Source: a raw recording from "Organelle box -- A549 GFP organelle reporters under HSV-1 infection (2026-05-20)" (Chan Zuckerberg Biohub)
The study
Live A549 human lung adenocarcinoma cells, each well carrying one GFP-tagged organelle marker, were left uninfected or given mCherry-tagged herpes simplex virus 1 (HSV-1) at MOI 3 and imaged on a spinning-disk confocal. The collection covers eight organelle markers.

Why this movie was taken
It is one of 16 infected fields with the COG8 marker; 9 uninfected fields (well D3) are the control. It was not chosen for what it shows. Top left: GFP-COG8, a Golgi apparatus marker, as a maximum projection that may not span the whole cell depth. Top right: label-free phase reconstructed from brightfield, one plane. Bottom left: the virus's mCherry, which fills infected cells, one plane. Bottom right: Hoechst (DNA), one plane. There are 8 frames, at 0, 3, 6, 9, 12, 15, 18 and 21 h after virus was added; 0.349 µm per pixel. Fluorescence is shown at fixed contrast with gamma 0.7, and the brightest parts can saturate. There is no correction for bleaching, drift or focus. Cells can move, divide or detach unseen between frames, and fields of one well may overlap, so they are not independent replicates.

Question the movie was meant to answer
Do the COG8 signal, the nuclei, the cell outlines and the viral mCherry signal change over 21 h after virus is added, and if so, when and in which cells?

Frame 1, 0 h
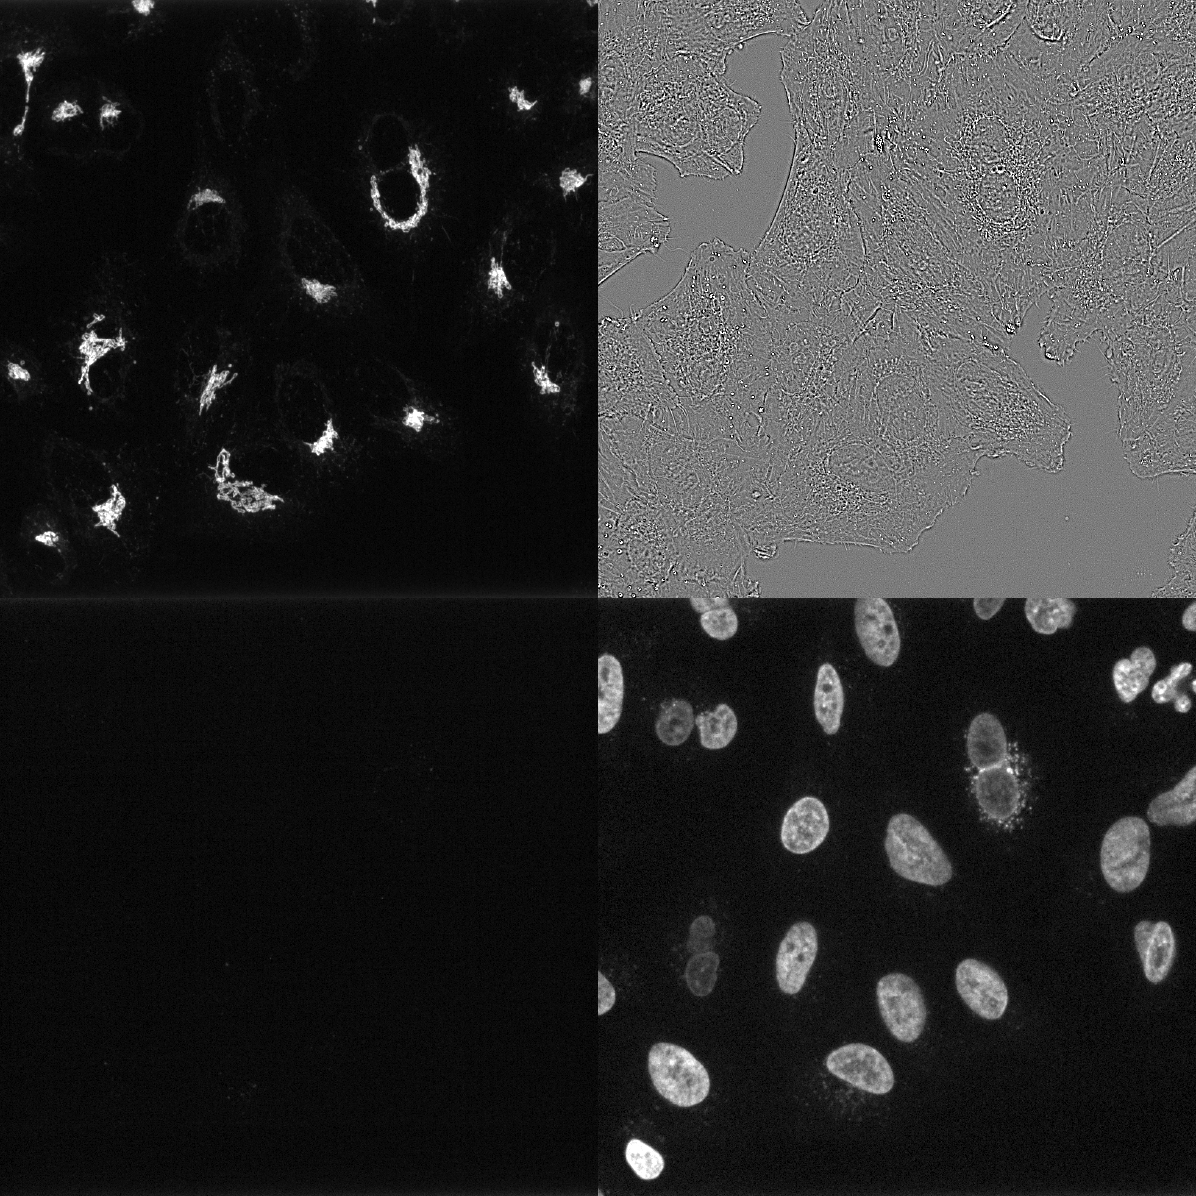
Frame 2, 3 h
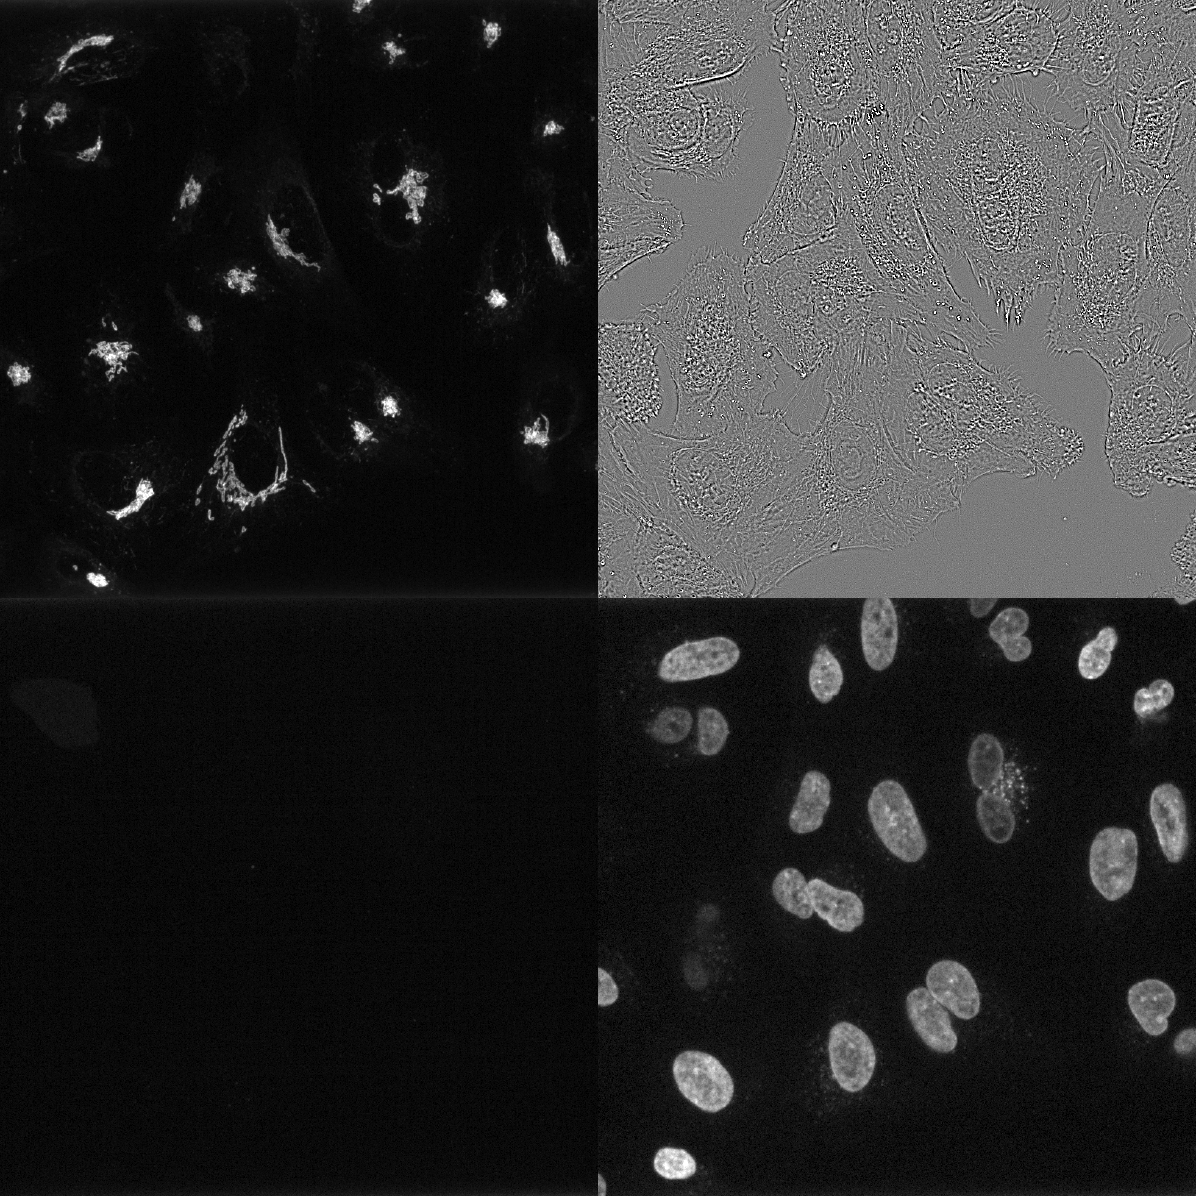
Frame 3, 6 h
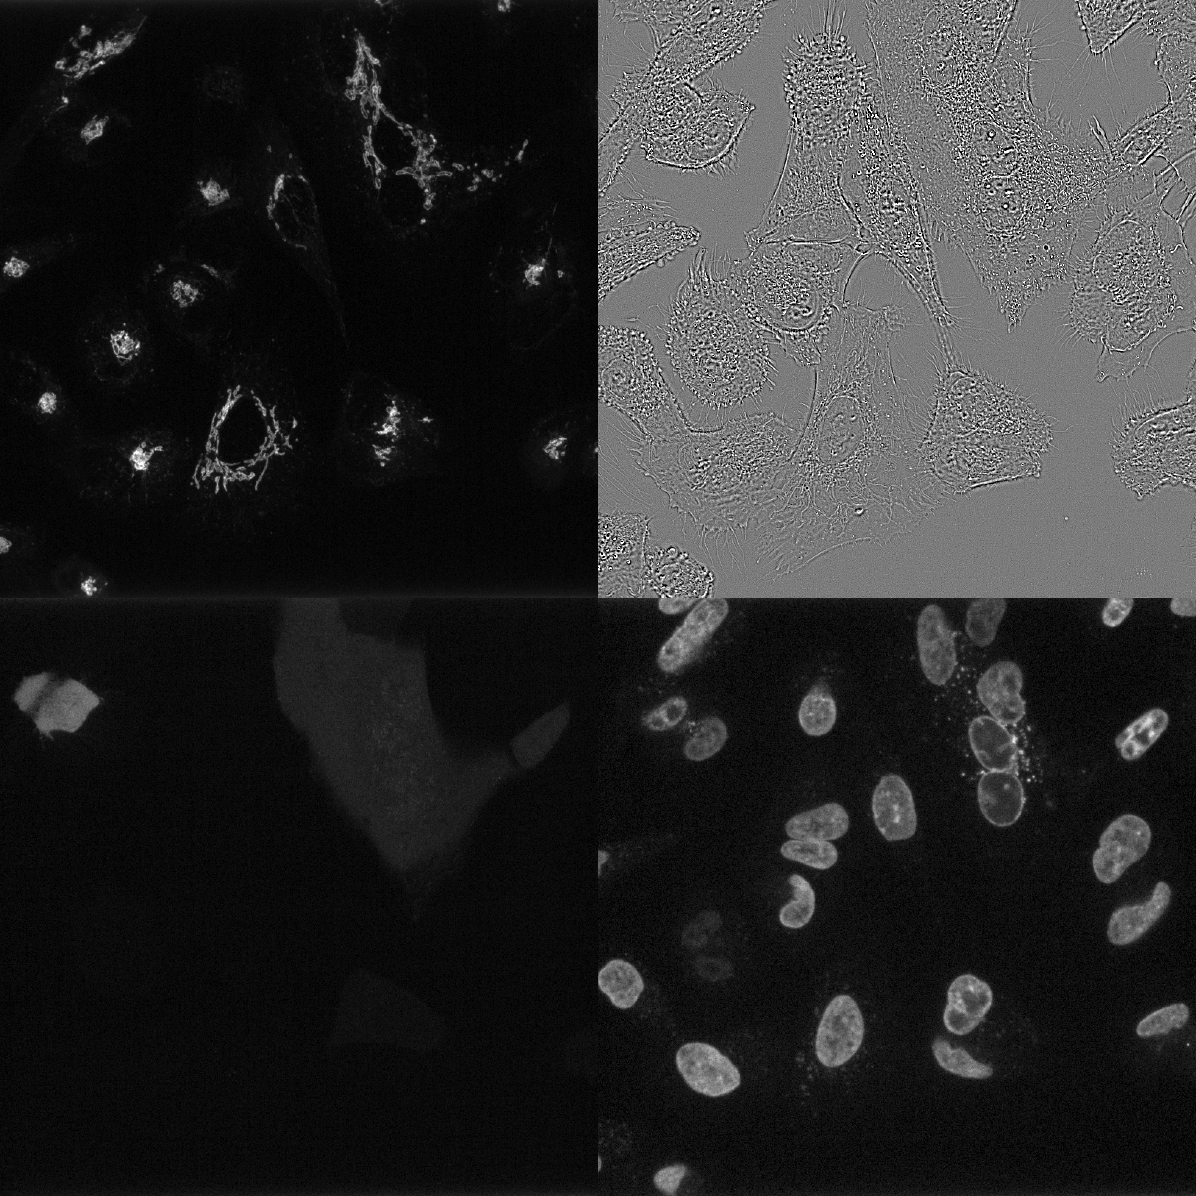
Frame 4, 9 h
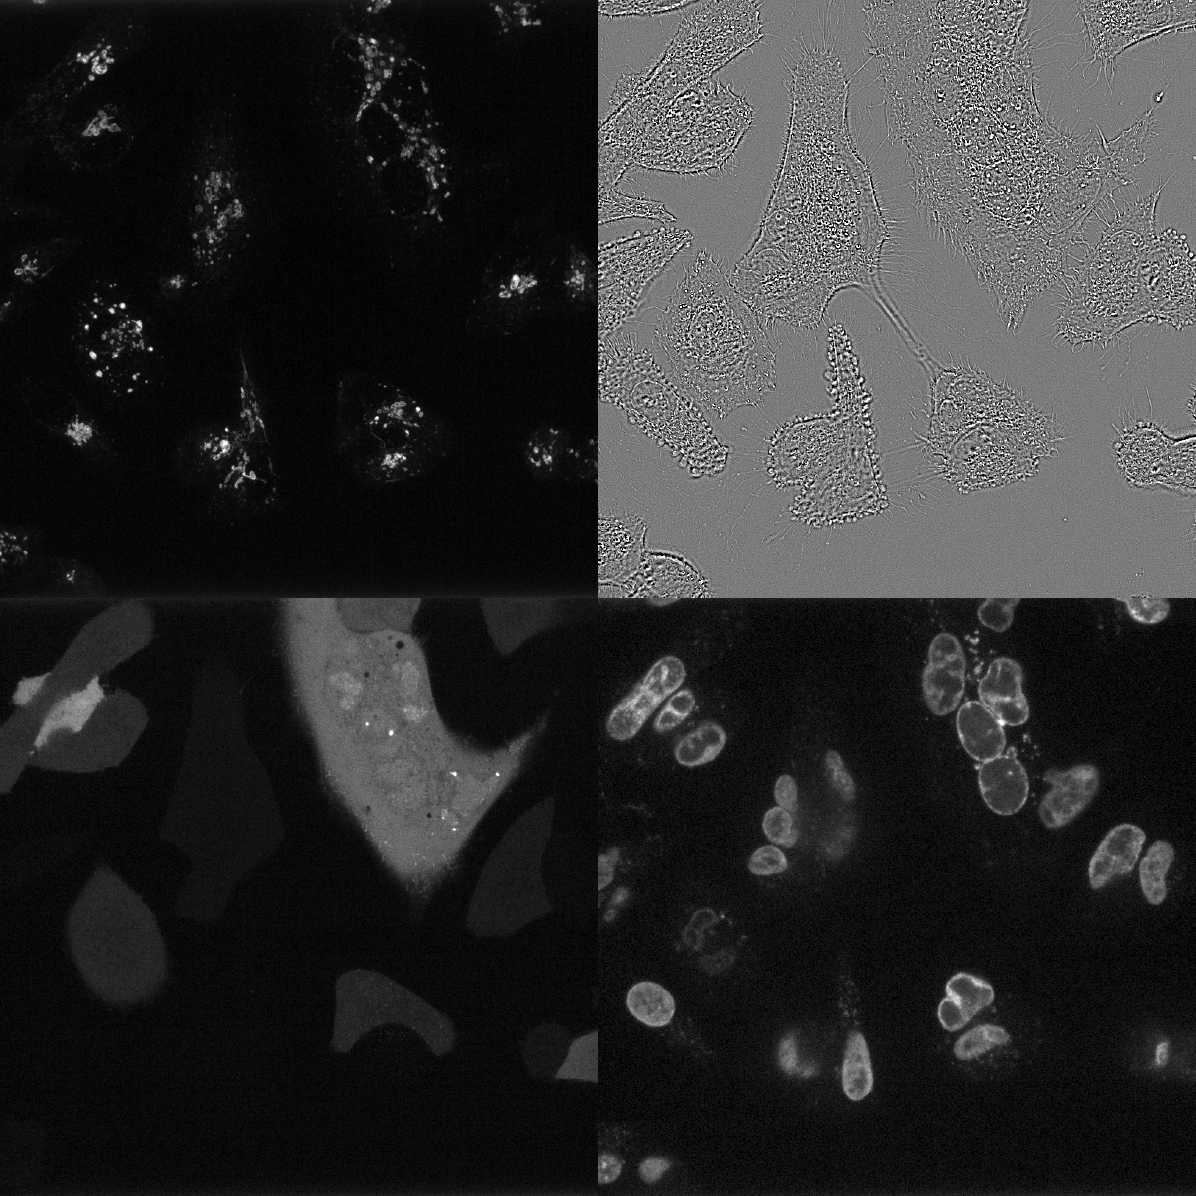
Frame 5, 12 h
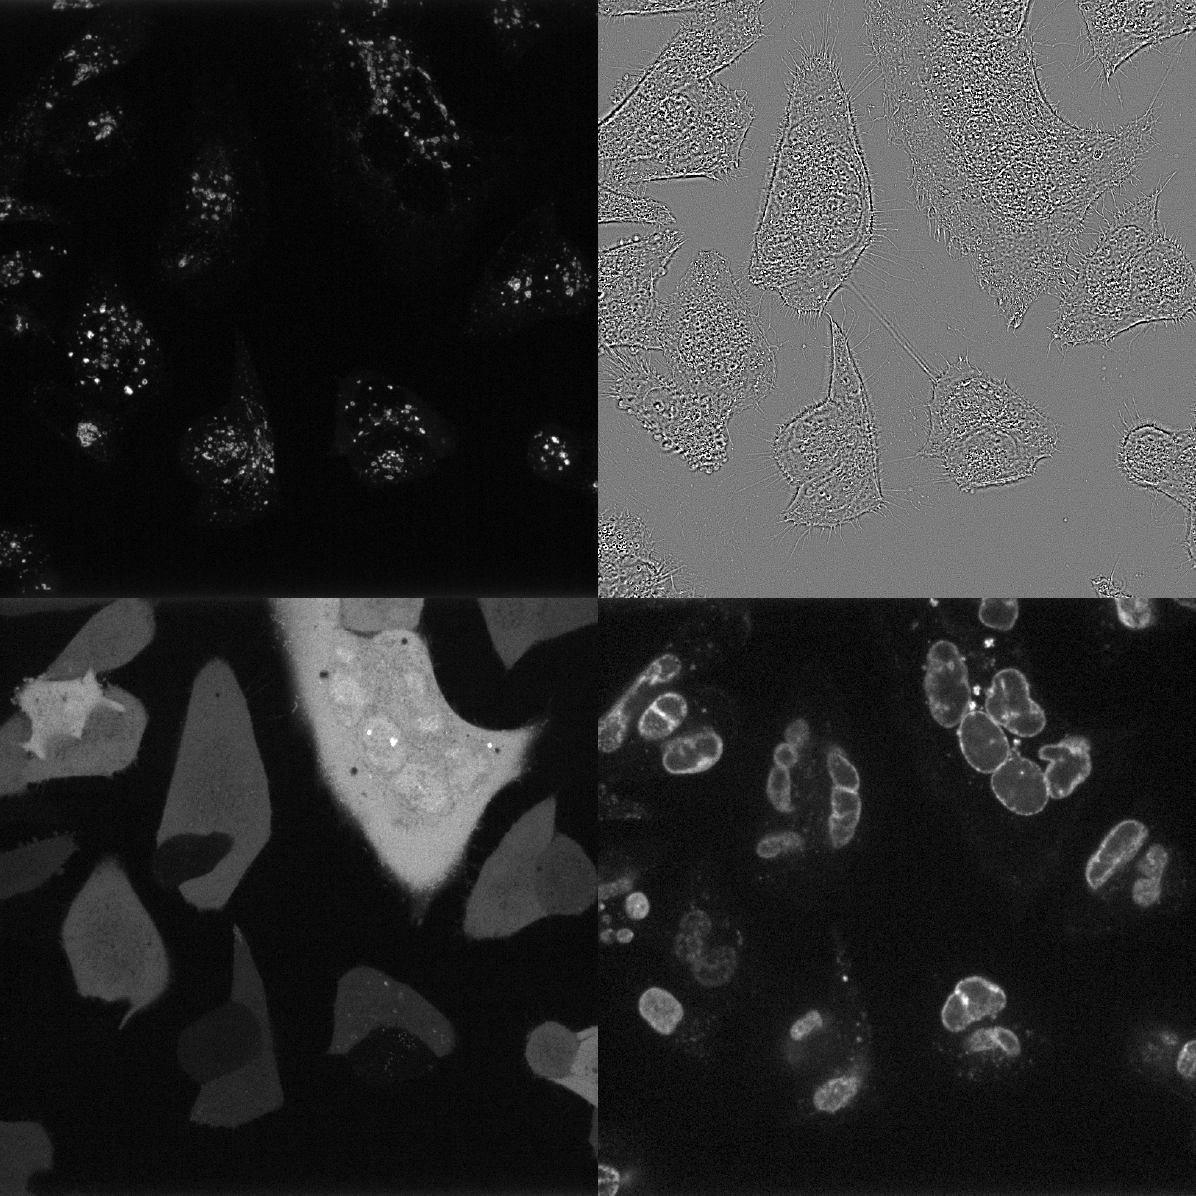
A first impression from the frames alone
Probable fusion begins when viral reporter is still faint. Seen: the large mass already has weak, near-uniform mCherry across several clustered nuclei at 6 h, and the tall cell encloses several nuclei at 9 h with barely detectable mCherry. Known: HSV-1 fusion from within needs gB, gD and gH/gL at the cell surface, while incoming particles can in some strains fuse cells directly (fusion from without). Inference: either one expressing cell was diluted by reporter-negative partners, the reporter lags the glycoproteins, or input virions helped join the cells. The first infected cell, much brighter at 6 h, did not form a comparable mass, so reporter level does not predict fusion.

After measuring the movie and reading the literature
Herpes-infected cells merge while their marker is dim
In four groups of lung cells, neighbours appear to have merged 3 to 9 hours after herpes virus was added while the virus's red marker was dim or not yet visible, which one newly marked cell sharing its marker with unmarked neighbours would explain.

What is missing comes first. There is no membrane or glycoprotein stain, no inhibitor, and only one frame every 3 h. Fusion is inferred from shared cytoplasmic mCherry and lost borders, and its order against reporter onset cannot be tested.

Four apparent early mergers could be followed in three of four infected fields of one well. In the main field, the large mass at 6 h has one dim level over four nuclei (11.5-12.6) with no step. Two of these nuclei were already paired at 0 h, so about two joined. A top-edge nucleus belongs to a dimmer overlapping cell, and a spindle cell appears absorbed by 9 h. The tall cell's apparent precursors were at background and bordered at 6 h; at 9 h the borders are gone and the level is uniformly weak (2.4-3.2), with one nearby nucleus outside. C3_14 resembles the mass: a cell at 0.49 at 3 h, then three nuclei at 8.3-10.6. C3_9 resembles the tall cell: 0.02 and 0.05, then 4.2-4.6 in one body. C3_5 does not show it by 9 h.

Faintness is partly spread. The mass carries about twice the integrated single-plane signal of the brighter first cell, and the tall cell about that of one other cell at 9 h. One newly expressing cell sharing with dark neighbours would suffice; this is inference. Two of four mergers had a barely positive precursor, two had none. The first reader's point on reporter level holds in two of two testable fields, too few to establish it.

Counts against a general claim: three or more nuclei in 3 of 28 mCherry bodies at 6 h and 3 of 76 at 9 h, by a segmentation that both misses and over-splits. The nuclear-cluster contrast with two uninfected fields at 6 h (3-20 nuclei against 0) is weak: uninfected fields reach 5/41 at 3 h, C3_9 equals its own start, and one main-field cluster looks unfused.

mCherry, Hoechst and phase are single planes; the GFP projection was not used, so projection did not create the mergers. A single plane can hide borders and misstate total signal, and 3 h gaps can misassign nuclei.

Fusion from without would be expected earlier: 30-45 min in one published case, and 0 of 5 bodies at 3 h were multinucleate. PMC5962101 is the nearest opened paper: wild-type HSV-1 rarely fuses cells, syncytial mutants do. The record has no paper. Verdict: early fusion likely and of a known kind; the reporter-independent claim is untested.

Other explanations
1. Fusion truly before reporter onset, glycoproteins leading mCherry (about 12%). For: 2 of 4 mergers had only background precursors. Against: one cell switching on between frames gives the same level after dilution; the reporter's promoter is not in the record.
2. Fusion from without by input virions (about 5%). For: no inhibitor used; residual virus could act late. Against: 0 of 5 mCherry bodies at 3 h held three or more nuclei, and the nuclear proxy does not rise from 0 to 3 h in any infected field; mergers are first seen at 6 or 9 h. A published case was evident at 30-45 min, with a particular strain and receptor, shown at MOI 50.
3. Overlap, or binucleate cells from failed division (about 13%). For: two nuclei of the mass were paired at 0 h; C3_5's dim bodies fit this; overlapping cells exist. Against: added nuclei with the same level in the mass and C3_14, and lost borders in the tall cell.
4. Lobed infected nuclei counted as several. Affects the tall cell, C3_9 and all automatic counts; it cannot explain nuclei that were far apart and later share one body, provided identities were followed correctly across 3 h.

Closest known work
Nearest opened: PMC5962101 (passages): wild-type HSV-1 rarely fuses cells; changes in gB, gK, UL20 or UL24 make it syncytial; salubrinal-induced fusion scored at 12 h is not reduced when the drug is added at 4 h and falls to 50% when it is added at 6 h. Same: HSV-1 fusion from within in the first half day. Differs: drug-induced, endpoint, no reporter followed. Left as new: live before/after frames in A549 of four mergers with dim or undetectable reporter.
PMC1779275 (passages): fusion from without by ANG path in CHO-nectin-2 cells with cycloheximide, evident at 30-45 min. Differs: virion-driven and earlier.
PMC10675736 (passages): strain-dependent HSV-1 syncytia in Vero at 24 h, MOI 0.01. Differs: fixed endpoint.
PMC13556964 (opened by keyword): review of syncytial HSV-1; the passages returned held nothing on timing.
Openings of abstracts only: PMC12499918, evolution of syncytial HSV-1 in culture; PMC10892784, hyperfusogenic gB of ANG.
No live comparison of reporter and fusion onset in A549 was found; the search sees only titles and abstracts of open papers.

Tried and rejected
MCherry segmentation at 3 h gave false regions at bright frame edges; ignored. The touching-nuclei proxy fails with crowding and counts unfused neighbours. Automatic nuclei-per-body counts were unreliable: five in the mass at 6 h, three at 9 h, against four and five by eye. The earlier claim that early multinucleate bodies repeat in 3 of 3 other fields was cut to 2 of 3 after the before/after check. 'Reporter level does not predict fusion': in both fields where it could be seen, the brightest cell at 3 h (main first cell 3.7; C3_14 1.3) was not in the body of three or more nuclei at 6 h, while a dimmer one was (0.5; 0.49). This agrees with the first reader, but with two fields and no control for cell size or contacts it is not established.

